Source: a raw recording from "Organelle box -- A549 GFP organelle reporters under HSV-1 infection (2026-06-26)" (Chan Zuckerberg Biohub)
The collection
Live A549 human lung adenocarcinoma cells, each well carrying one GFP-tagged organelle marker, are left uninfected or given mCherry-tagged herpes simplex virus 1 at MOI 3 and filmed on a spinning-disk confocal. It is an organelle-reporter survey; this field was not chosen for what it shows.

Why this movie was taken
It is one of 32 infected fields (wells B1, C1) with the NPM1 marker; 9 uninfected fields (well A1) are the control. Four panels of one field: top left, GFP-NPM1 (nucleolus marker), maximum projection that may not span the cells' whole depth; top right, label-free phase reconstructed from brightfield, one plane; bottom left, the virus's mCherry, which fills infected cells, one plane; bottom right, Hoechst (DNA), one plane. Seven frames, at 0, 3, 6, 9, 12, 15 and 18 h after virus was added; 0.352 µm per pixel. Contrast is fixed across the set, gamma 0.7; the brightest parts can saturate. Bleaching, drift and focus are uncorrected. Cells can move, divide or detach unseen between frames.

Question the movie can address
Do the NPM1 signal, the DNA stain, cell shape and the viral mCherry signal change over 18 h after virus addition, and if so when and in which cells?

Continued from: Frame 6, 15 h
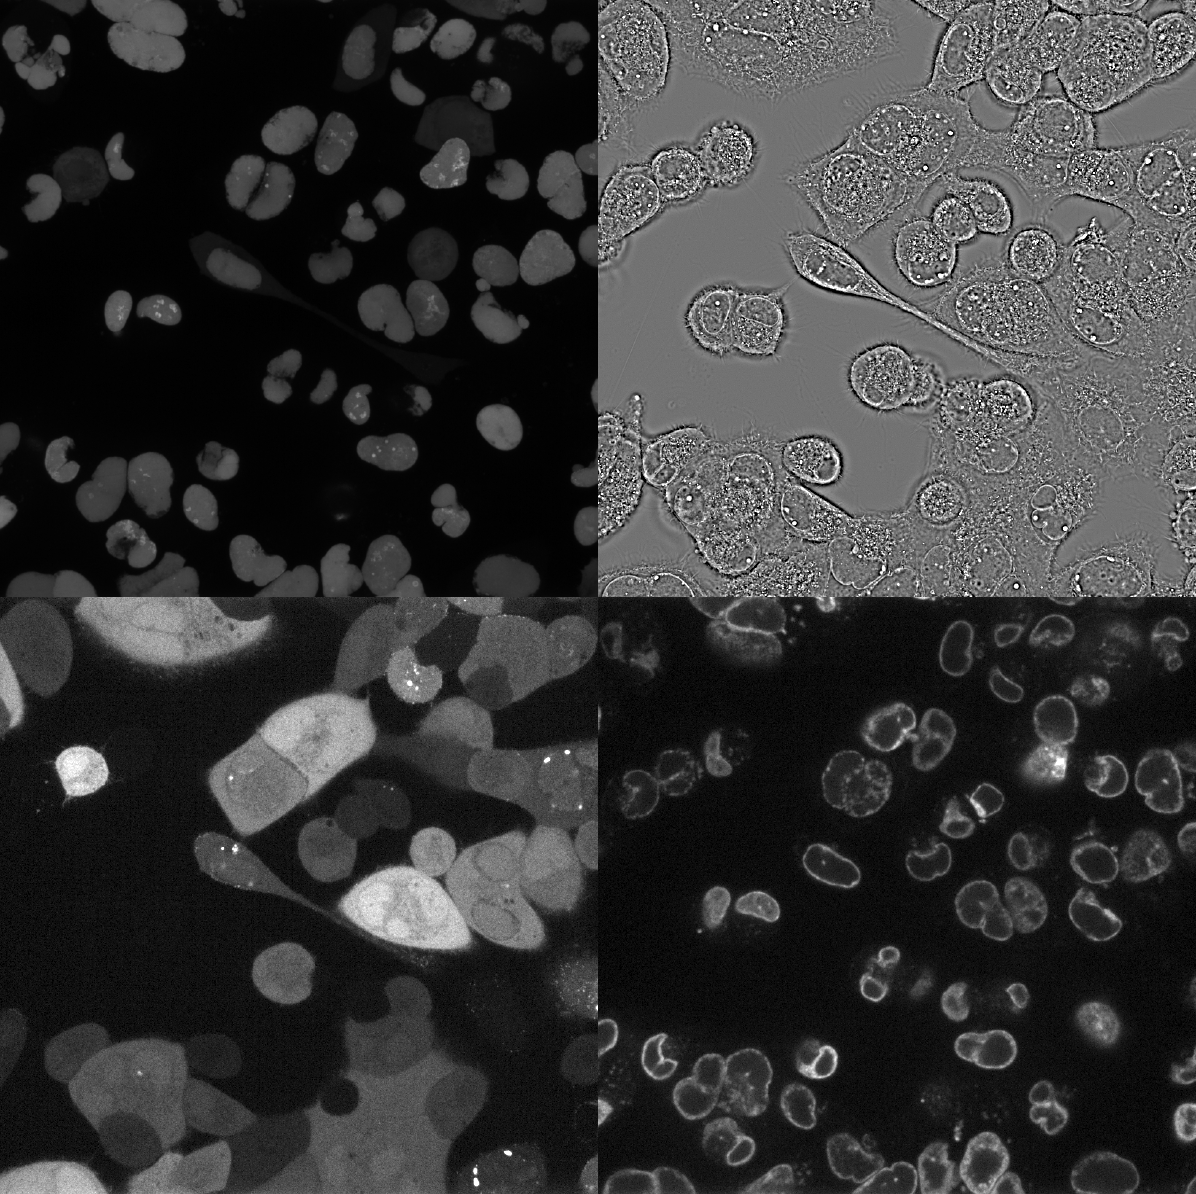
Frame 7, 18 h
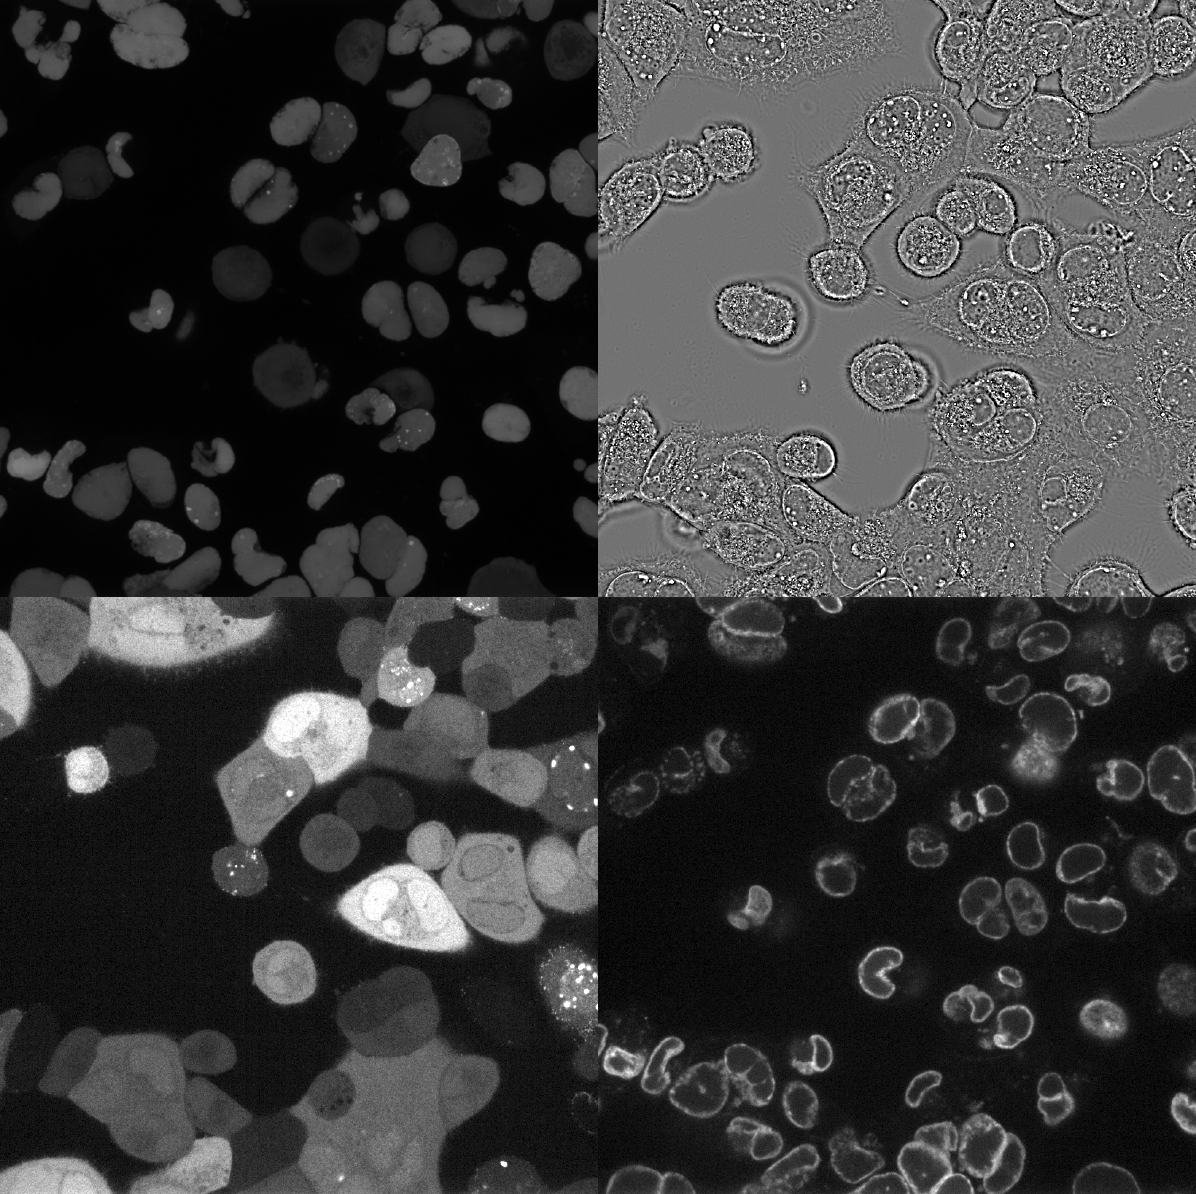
Loss of nuclear NPM1 confinement has spread to more cells. The spindle cell has pulled in its tail and rounded, and NPM1, nuclear-enriched at 15 h, now fills it evenly. Two already rounded cells with lobed or notched NPM1-filled nuclei at 15 h have made the same switch. All three retain Hoechst-rimmed nuclei and mCherry, so a leaky envelope remains the likely explanation, with failed import the alternative.

Other cells retain NPM1 in the nucleus while mCherry also becomes concentrated there. In the brightest area and the brighter cell of the adjoining pair, the nuclear mCherry excess seen at 15 h is now obvious, at least 1.1 to 1.3 times the cytoplasm; the moderately bright sheet low in the layer shows a similar excess in its clustered nuclei. These nuclei still maintain a barrier or retain proteins by binding. Why mCherry concentrates there is unclear. The edge cell, as bright as any yet NPM1-filled, shows that expression level does not decide which course a cell takes.

The two mCherry-negative rounded cells, already touching at 15 h, have lifted partly out of focus; only one distinct nucleus remains visible, lobed, with denser Hoechst and one small NPM1 spot. Stress or early death is plausible, though rotation could hide the other nucleus. In the brightest area the last branched cluster has dispersed to faint specks; elsewhere a few nuclei keep small NPM1 spots, so nucleolar dispersal remains incomplete.

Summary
HSV-1 turns the host nucleus into a site for viral transcription and DNA replication, displacing nucleoli and chromatin. At 0 h most nuclei hold dense NPM1-rich nucleoli, although some already have weak or nearly uniform NPM1. Many nucleoli loosen by 3 h, before mCherry is detectable. At 6 h faint mCherry appears in a few cells, and chromatin withdraws towards the rim in several nuclei, probably as replication compartments expand. Viral expression spreads at 9 h to reach most cells by 12 h, but unevenly. Meanwhile nucleoli break down, nuclei become notched, and cells retract or round, probably through cytoskeletal and adhesion changes. By 15 h nucleoli are mostly reduced to small spots and Hoechst is rim-like in most nuclei. NPM1 spreads through the cell body in one cell at 12 h, a few by 15 h and more by 18 h, consistent with a leaky envelope. Other cells keep NPM1 nuclear while mCherry becomes enriched in their nuclei; reporter level does not predict which.

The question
Yes: all four readouts change, and the uninfected fields do not show these sustained changes. NPM1 nucleoli loosen at 3 h and largely disperse by 12–18 h: the bright-to-typical NPM1 ratio within nuclei falls from about 3.4 to 1.3, while in three uninfected fields it stays at 2.6–4.3. Hoechst is clearly rim-like in about a third of nuclei at 9 h and two thirds by 15–18 h, against at most a quarter without virus. Cell-free area grows from under 1% to about 20% by 12 h, whereas uninfected layers close their gaps. mCherry is first detectable at 6 h; about a quarter of nuclei lie in positive cells at 9 h, two thirds at 12 h and nine tenths at 18 h. A second infected well follows a similar course, with earlier nuclear change. Bleaching, Hoechst or imaging stress therefore cannot explain the main changes, although there is only one control well. One cell with a smooth, Hoechst-filled nucleus and nearly uniform NPM1 stayed mCherry-dark to 9 h and only weakly above background by 18 h; similar nuclei occur without virus, so NPM1 uniformity alone does not indicate infection. The 3 h gaps limit single-cell ordering.

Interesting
1. NPM1 leaves the nucleus from 12 h, in modest expressers such as the spindle cell and in the very bright edge cell, while Hoechst rims persist. This could mean envelope leakage or failed import. I am confident of the redistribution, not the cause. An NLS-tagged fluorescent protein, a lamin marker and photobleaching, filmed every few minutes, could separate these.

2. From 15 h mCherry becomes enriched in some nuclei while NPM1 stays there, in the brightest cells and in a moderately bright sheet. The reporter or its fusion partner may bind viral compartments or be imported late. The enrichment is clear, its basis unknown; identify the construct, then co-stain ICP8 and use a replication inhibitor.

3. Some cells probably fuse. Low in the layer, one even mCherry sheet encloses several clustered nuclei at 15–18 h, and in another infected well separate cells become one mCherry-filled cell with six nuclei by 12 h. Confidence is moderate here, because the sheet is cut by the field edge. The brightest area's two nuclei could instead be a pre-existing binucleate cell, and the adjoining pair keeps a sharp boundary. A membrane dye, or mixed cells with two cytoplasmic labels, would test it.

